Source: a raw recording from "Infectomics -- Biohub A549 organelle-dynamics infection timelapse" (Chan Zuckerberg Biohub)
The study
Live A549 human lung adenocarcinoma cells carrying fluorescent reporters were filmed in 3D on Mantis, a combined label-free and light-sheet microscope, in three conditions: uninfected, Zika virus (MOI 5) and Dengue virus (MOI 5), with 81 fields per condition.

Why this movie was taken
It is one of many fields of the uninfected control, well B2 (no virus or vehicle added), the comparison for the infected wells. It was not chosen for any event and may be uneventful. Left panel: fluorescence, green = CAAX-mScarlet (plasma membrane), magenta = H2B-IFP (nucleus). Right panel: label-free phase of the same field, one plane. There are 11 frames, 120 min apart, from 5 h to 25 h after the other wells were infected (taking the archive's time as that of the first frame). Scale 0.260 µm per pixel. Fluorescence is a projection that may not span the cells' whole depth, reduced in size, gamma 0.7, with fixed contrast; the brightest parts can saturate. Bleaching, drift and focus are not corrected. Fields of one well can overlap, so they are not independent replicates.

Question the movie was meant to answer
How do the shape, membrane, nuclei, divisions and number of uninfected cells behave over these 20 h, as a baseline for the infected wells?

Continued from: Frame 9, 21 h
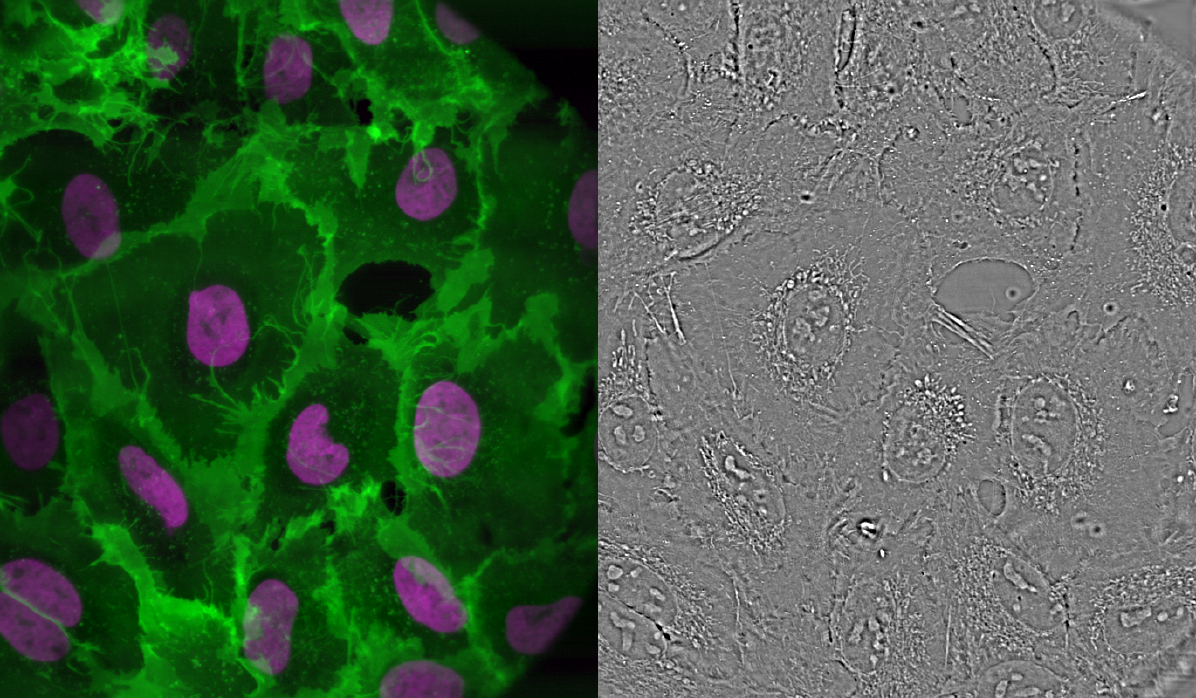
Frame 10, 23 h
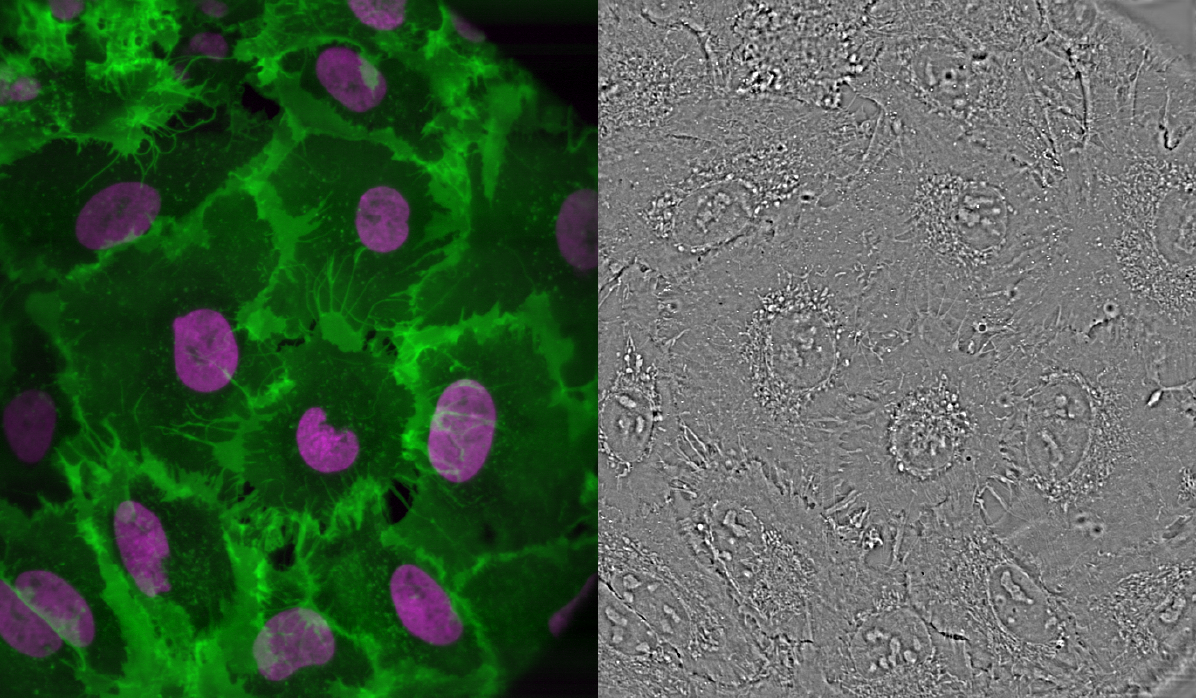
The sheet has nearly finished healing the division gap, again by spreading rather than mitosis. The right daughter has crawled across the former hole, leaving only slits where it meets the bent-nucleus cell. From a CAAX-rich tongue at that border, fine threads fan back over ground the daughter now covers, probably retraction fibres it has overrun.

The bent-nucleus cell has meanwhile drawn in: fringes and small gaps ring its edge, its nucleus is smaller, about 205 rather than 245 µm², and granules now crowd over the nucleus. H2B looks slightly brighter and more mottled, with nucleoli hard to see. Contraction could explain this, but so could early prophase; the cell has not rounded and no separate chromosomes are resolved.

Near the upper-left margin, a coarsely granular cell mass has piled-up CAAX-rich membrane, and the dim nucleus beside it looks much smaller. Thickening or nuclear tilt is possible, as is early death, but no fragmented chromatin is visible. The elongated nucleus at lower left now has a ragged edge, so nuclear irregularity continues without virus. The former cleft nucleus, near the lower margin, is instead broad and gently lobed with clear nucleoli; it has grown from about 230 µm² at 13 h to 300 µm², as expected of a cell progressing through interphase.

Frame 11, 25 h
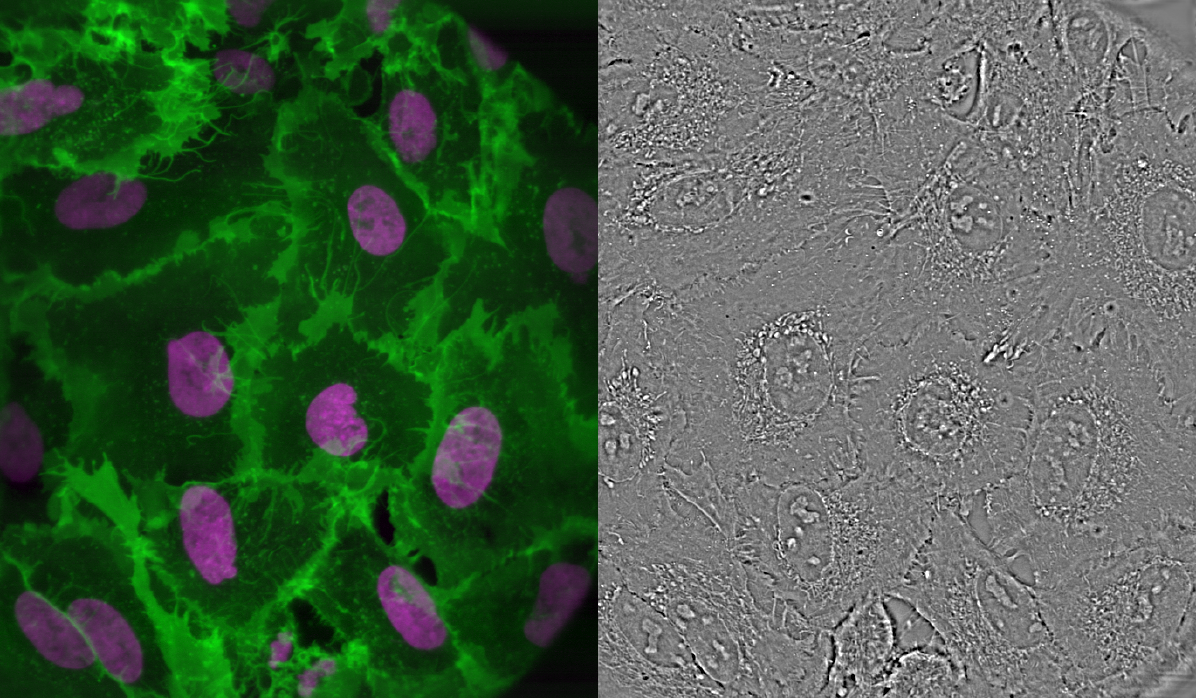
The cell with the formerly cleft nucleus, near the lower margin, has probably just divided. At 23 h it had one broad, lobed nucleus with visible nucleoli; now two small, irregular H2B masses of about 45 and 55 µm² lie where it was, beside paired refractile bodies in phase. Their size is close to the compact masses of the 17 h division, which suits telophase or very early G1. Its retraction opened a new gap, as at 17 h. The H2B is dim and uneven, however, so apoptosis is not excluded, and no later frame shows respreading.

The bent-nucleus cell is still in interphase: its nucleus remains notched and uncondensed and has regained its size, and its cell has re-covered most of the slits beside the right daughter, so contraction explains its 23 h state better than prophase. The upper-left cells also argue against early death, because the granular pile-up has dispersed and larger, intact nuclei lie there.

Over 20 h, then, these uninfected cells show at least one clear division and other likely ones, repeated gap opening and sealing within a sheet that has become nearly closed, and largely reversible nuclear deformation, with no confirmed death. Rounding, retraction or lobed nuclei alone therefore cannot signify infection.

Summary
A549 cells maintain this sheet by balancing adhesion, contractility and crawling, and they release most of their attachment to divide. Over 20 h they turned an open culture, about 30% bare at 5 and 7 h, into a nearly closed sheet, under 1% bare by 23 h. At 5 h one cell was in prometaphase or metaphase, anchored by retraction fibres, and by 7 h two small respreading cells had probably replaced it. A second division by 9 h is likely, though which cells are its daughters is uncertain. From 9 to 15 h migration dominated: bare area fell to about 10% at 11 h and 6% at 13 h, even as small new openings formed and contacts were exchanged. The large upper-right cell, probably in late G2 or prophase at 15 h, had divided by 17 h. Its rounding left a large hole, while its daughters decondensed their chromatin and spread. The daughters and neighbours reduced the hole to one opening by 21 h and nearly sealed it by 23 h. At 25 h the formerly cleft nucleus, near the lower margin, was replaced by two small H2B masses beside refractile bodies, probably another division, though death remains possible. Nuclei bent, folded and partly recovered throughout.

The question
This movie answers the question partly. Shape and membrane behaviour are clear: uninfected cells spread, ruffle, retract and overlap, with CAAX concentrated at contacts, and gaps open and reseal while cover rises overall. Nuclei stay mostly oval, but notches, knobs and bends occur without virus. One division is well supported (15 to 19 h), the 5 to 7 h division is very likely, and two others are probable but less certain (7 to 9 h and 25 h). In another uninfected field of this well, similar refractile paired bodies with small dim H2B patches gave way within 2 h to two spread cells with lobed nuclei, which favours division for both. Visible nuclei rise from about 13 to nearly 20, but cells cross the field edges, so this is not a growth rate. No death is confirmed. Two-hour sampling and one field cannot give division or death rates, and nothing here measures a difference from infected wells.

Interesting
1. One nucleus, followed through all frames, is bent by 7 h, straightens at 13 h, curves again around a granule cluster by 17 h and is still notched at 25 h. Centrosome-Golgi crowding or cytoskeletal pulling could shape it. I am confident of the deformation and granules, but not the cause. Centrosome, Golgi and microtubule markers, with brief nocodazole or blebbistatin treatment, would test it.

2. The central nucleus carries an H2B-filled knob from 5 h that shrinks to a corner by 21 h. Its H2B is as bright as the nuclear body at 13 and 15 h, whereas blebs elsewhere hold about half the DNA density (PMC11883270), so a small lobe is more likely than a classical bleb. My confidence is moderate. Lamin B1 and A/C staining, plus a leaking nuclear-import reporter to detect rupture, would help.

3. Two lower-left nuclei lie against a CAAX-rich line in every frame from 15 h to 25 h. They were already separate cells about 34 µm apart at 5 h and approached gradually, so they are neighbours that moved together rather than sisters born in this movie. Whether one cell overlaps the other is unclear. Full 3D stacks, 10-minute imaging and a junction marker would decide.

